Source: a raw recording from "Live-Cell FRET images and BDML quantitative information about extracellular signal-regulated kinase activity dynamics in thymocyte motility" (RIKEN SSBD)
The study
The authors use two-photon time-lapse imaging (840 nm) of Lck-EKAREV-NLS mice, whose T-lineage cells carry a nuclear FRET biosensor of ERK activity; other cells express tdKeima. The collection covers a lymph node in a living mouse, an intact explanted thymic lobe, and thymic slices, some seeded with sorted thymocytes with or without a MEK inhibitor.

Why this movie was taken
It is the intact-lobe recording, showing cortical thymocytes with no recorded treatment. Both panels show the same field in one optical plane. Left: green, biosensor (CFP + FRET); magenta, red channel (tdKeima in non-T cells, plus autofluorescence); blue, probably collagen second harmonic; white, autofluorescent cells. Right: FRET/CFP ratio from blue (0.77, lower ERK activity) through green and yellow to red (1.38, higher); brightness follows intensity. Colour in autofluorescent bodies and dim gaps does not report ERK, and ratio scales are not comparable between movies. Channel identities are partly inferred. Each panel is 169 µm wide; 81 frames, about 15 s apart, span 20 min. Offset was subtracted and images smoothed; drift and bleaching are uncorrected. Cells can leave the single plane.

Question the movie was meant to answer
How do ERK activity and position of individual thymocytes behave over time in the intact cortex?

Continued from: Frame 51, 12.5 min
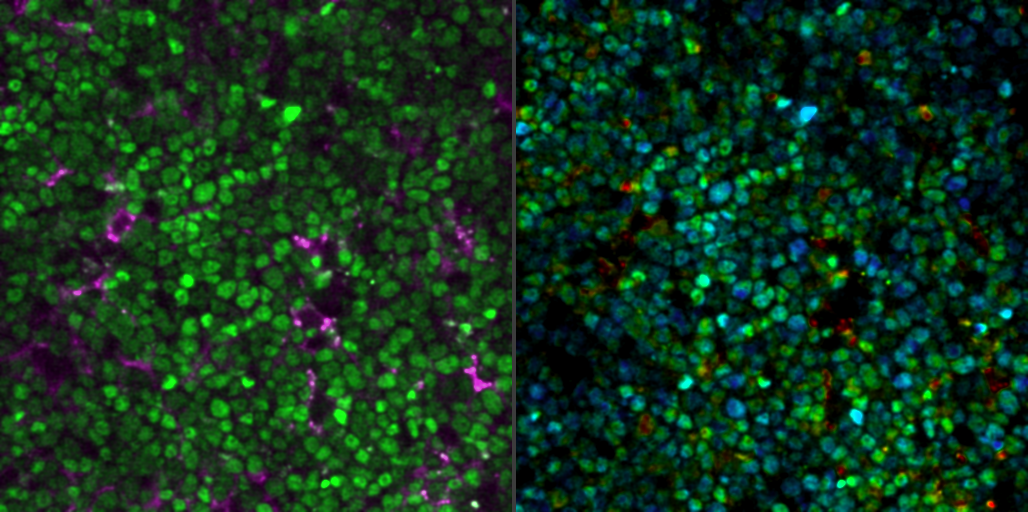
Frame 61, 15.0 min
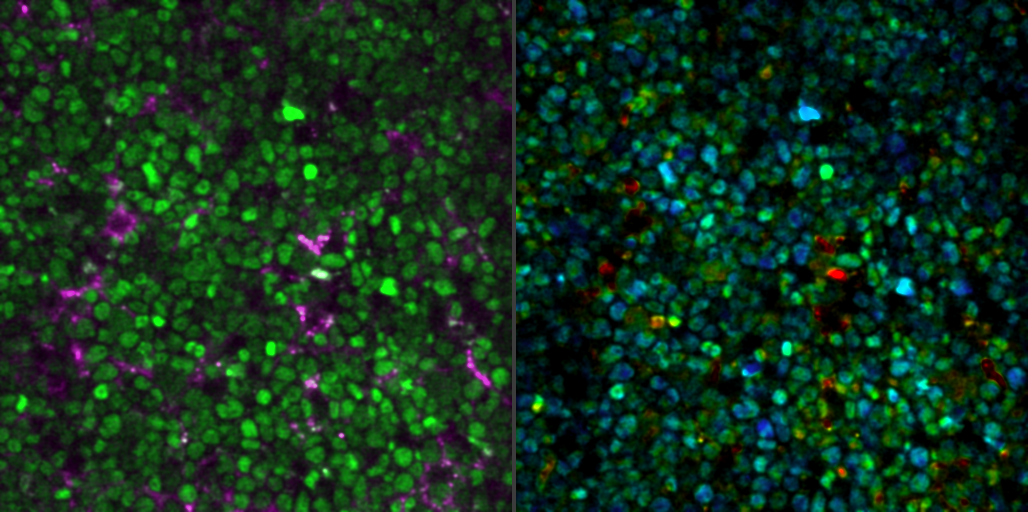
Two thymocytes give strong candidate ERK rises. A small bright nucleus left of the central stroma starts low, at a ratio of about 0.98 at 12.8 min, then climbs through 1.08, 1.14 and 1.18 to about 1.29 at 14.0 min and the top of the range at 14.5 min, within about 2 µm, with biosensor signal and no clear autofluorescence. A rise over 1.75 min suits TCR-driven MEK–ERK signalling, although the nucleus narrows midway. It is gone by 15.0 min, so its shut-off cannot be seen.

Near the lower-left edge, a second nucleus keeps its place, size and biosensor brightness, yet jumps from about 1.0 at 12.5 min to 1.28 at 12.8 min, peaks at 13.8 min and eases to about 1.2 from 14.2 min. Focal depth explains this poorly because its brightness hardly changes. However, the first step is fast for this biosensor, an autofluorescent body lies alongside, and later it merges with neighbours. A third body, farther left of the stroma, flickers between intermediate and high rather than pulsing.

The brightening high-ratio rod on the central stroma is autofluorescent, not ERK activation. Nuclei now occupy part of the dark space beside it, reversing its earlier broadening; thymocytes entering or depth drift could explain this.

The bright low-ratio thymocyte near the top remains almost stationary, again separating low ERK from movement. Below it, an intermediate-ratio nucleus rounds up and shifts about 6 µm from 14.2 to 15.0 min, probably crawling.

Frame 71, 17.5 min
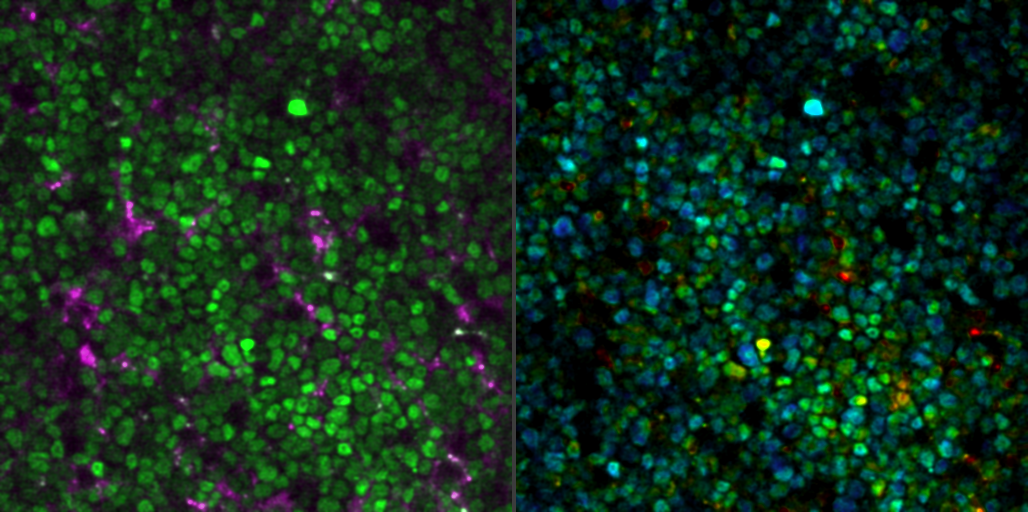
Two thymocytes probably crawl here, with different ERK behaviour. The bright one that appears below the dark gap left of the lower central stroma holds an intermediate ratio, about 1.08, until 16.5 min, then reads about 1.19 at 16.8 min and 1.23 by 17.5 min. It travels about 10 µm from 15.5 to 17.5 min, some 6 µm of that during the last 1.2 min, whereas the stromal rod shifts only about 2 µm. It lacks autofluorescence once clear of its neighbour, so this is a fair candidate for a gradual ERK rise, and it shows that a modest rise need not mean arrest. Its nucleus also shrinks, so turning, leaving the plane or condensation could contribute.

The intermediate-ratio nucleus near the top moves about 9 µm from 15.0 to 16.8 min without a sustained ratio change, supporting the earlier suspicion that it was crawling. The bright low-ratio thymocyte above it rounds up but hardly moves.

Near the lower-right edge, between tdKeima-positive processes, a nucleus comes up from low ratio and stays high, about 1.22–1.38, from 15.2 to 17.2 min in one place, before dimming out. Two minutes of high ratio with low red signal makes sustained ERK activity likely, though its onset coincides with it sharpening into view. Elsewhere toward the lower right, nuclei become slightly brighter around 16.8 min but their typical ratio does not change, so there is no coordinated activation.

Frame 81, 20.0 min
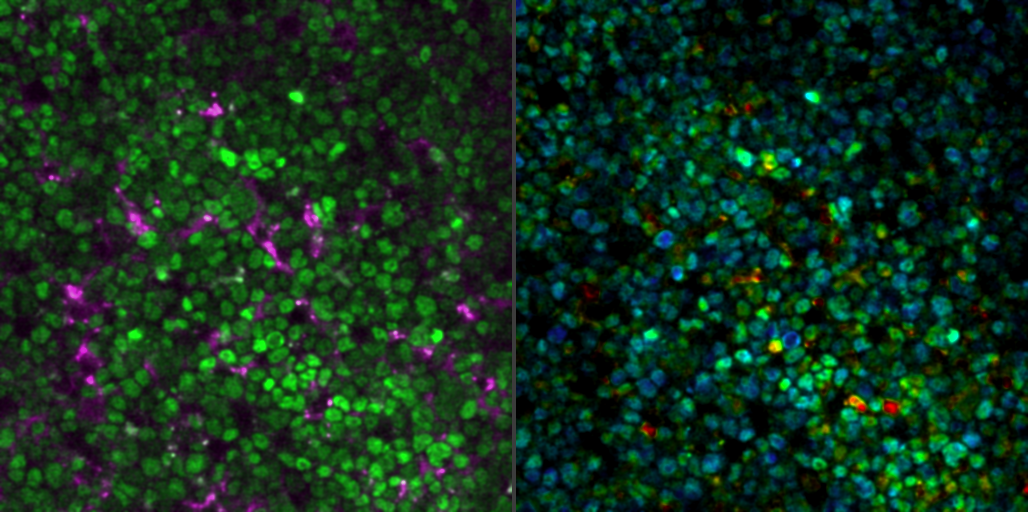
One thymocyte toward the lower right now shows a clear ERK rise that stays up. Its nucleus reads about 1.06 at 18.5 min, 1.22–1.25 at 18.8–19.0 min and 1.36 at 19.2 min, then holds about 1.30 to 20.0 min, within about 1 µm and with strong, steady biosensor signal and little red signal. A stepwise rise followed by a plateau suits TCR-driven signalling in a cell that is not moving. The high-ratio body next to it overlaps an autofluorescent spot and dim earlier signal, so it is not comparable evidence.

The crawling thymocyte whose ERK seemed to be rising now looks like a sustained case. Its bright nucleus stays at about 1.15–1.26 from 17.5 to 20.0 min and broadens again at 18.0 min, so the earlier rise is less likely to reflect only departure from the plane or condensation. It also travels only about 4–5 µm, against about 10 µm before. TCR signalling could be both maintaining ERK and slowing the cell, but one cell cannot establish that.

A second thymocyte, below the bright low-ratio one, is a counterexample: while crawling about 10 µm between 18.0 and 19.5 min at full size, its ratio goes from 1.10 to a peak of 1.24 at 18.5 min and back to about 1.15. Its identity is uncertain by 20.0 min.

The cortex ends as it began, a mosaic of individual ERK states, with no tissue-wide wave and no consistent link to movement.

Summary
Cortical thymocytes crawl through stroma while testing their T-cell receptors on self-peptide–MHC; receptor engagement is known to drive Ras–Raf–MEK–ERK signalling, which the nuclear biosensor reports. Throughout the 20 min, most cells stayed at low to intermediate ERK activity, with scattered high cells, only weak resemblance between neighbours and no tissue-wide wave.

Several thymocytes probably held high ERK for one to two minutes: a compact one from 0.0 to 2.0 min, one by the central stroma from 2.8 to 4.0 min, and one near the lower-right edge from 15.2 to 17.2 min. The best candidate rises, in nuclei that kept position and biosensor signal, came at 8.2–9.5, 12.5–13.8, 12.8–14.5 and 18.5–19.2 min. The last then held to 20.0 min; most apparent falls elsewhere coincided with shrinking, merging or lost nuclei.

A low-ERK thymocyte crawled about 12 µm along and past stroma (8.2–9.8 min). Another moved about 10 µm (15.5–17.5 min), its ratio rising from 16.8 min, then kept that ratio while moving less until 20.0 min. A bright low-ratio cell near the top stayed low and almost still from 9.0 to 20.0 min.

Abrupt replacement of neighbours, probably depth shifts, is concentrated before 4.3 min, with another at 8.5–8.8 min; later turnover is gradual. The typical ratio falls from about 1.03 to 0.98 in the first 6–7 min and is then flat, while brightness keeps falling. Less than half of that fall is seen within followed nuclei, so sampling depth and bleaching prevent reading it as falling ERK.

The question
The movie answers it partly. ERK differs between adjacent thymocytes throughout. Single cells can hold their state for minutes, whether low (9.0–20.0 min) or raised (17.5–20.0 min), and rises over about 1–2 min are well supported (8.2–9.5, 12.8–14.5 and 18.5–19.2 min).

It does not establish the duration or frequency of spontaneous pulses. The closest to complete are a rise with partial fall at 8.2–10.5 min, one at 12.5–15.0 min whose end merges with neighbours, and a modest one in a crawling cell at 18.0–19.5 min.

Movement has no detectable overall relation to ERK: across about 2,700 followed nuclei, ratio and net displacement are essentially uncorrelated. The few with persistently high ratios moved slightly less (about 1.1 against 1.5 µm/min), as expected if TCR signalling slows cells, but this was not significant among bright nuclei alone. Fast cells are under-represented because they are hard to follow in one plane.

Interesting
1. The low-ERK thymocyte moved along tdKeima-positive stroma at about 12 µm/min without a detectable rise (7.8–9.0 min), then slowed. That is nearer the 12–16 µm/min reported after selection than the 6–8 before it (PMC4528182), so it may be a selected cell in transit, or contact alone may be insufficient without a suitable ligand. Confidence is moderate for the movement and low for the mechanism. Volumetric imaging with labelled stromal types and a maturation marker, comparing MHC-deficient and normal hosts, would test this.

2. Bright nuclei with intermediate or higher ratios are more frequent toward the lower right throughout, where the typical ratio is about 0.02–0.06 above that of the upper right. This could reflect a local niche or maturation stage, but tissue depth or uneven detection could mimic it. Confidence is low. Mapping ratios in three dimensions, with maturation markers and a phosphorylation-dead biosensor, would separate these.

3. Stroma-edged dark spaces narrowed, broadened and refilled with nuclei (8.8–15.0 min). Phagocytes or epithelial cells may be reshaping and redirecting thymocyte traffic. Confidence is low, though depth drift is a less complete explanation here: after 9 min abrupt replacements stop and one bright nucleus stays in the plane for 11 min. Drift-corrected stacks with a macrophage or epithelial membrane reporter would show whether these cells move.

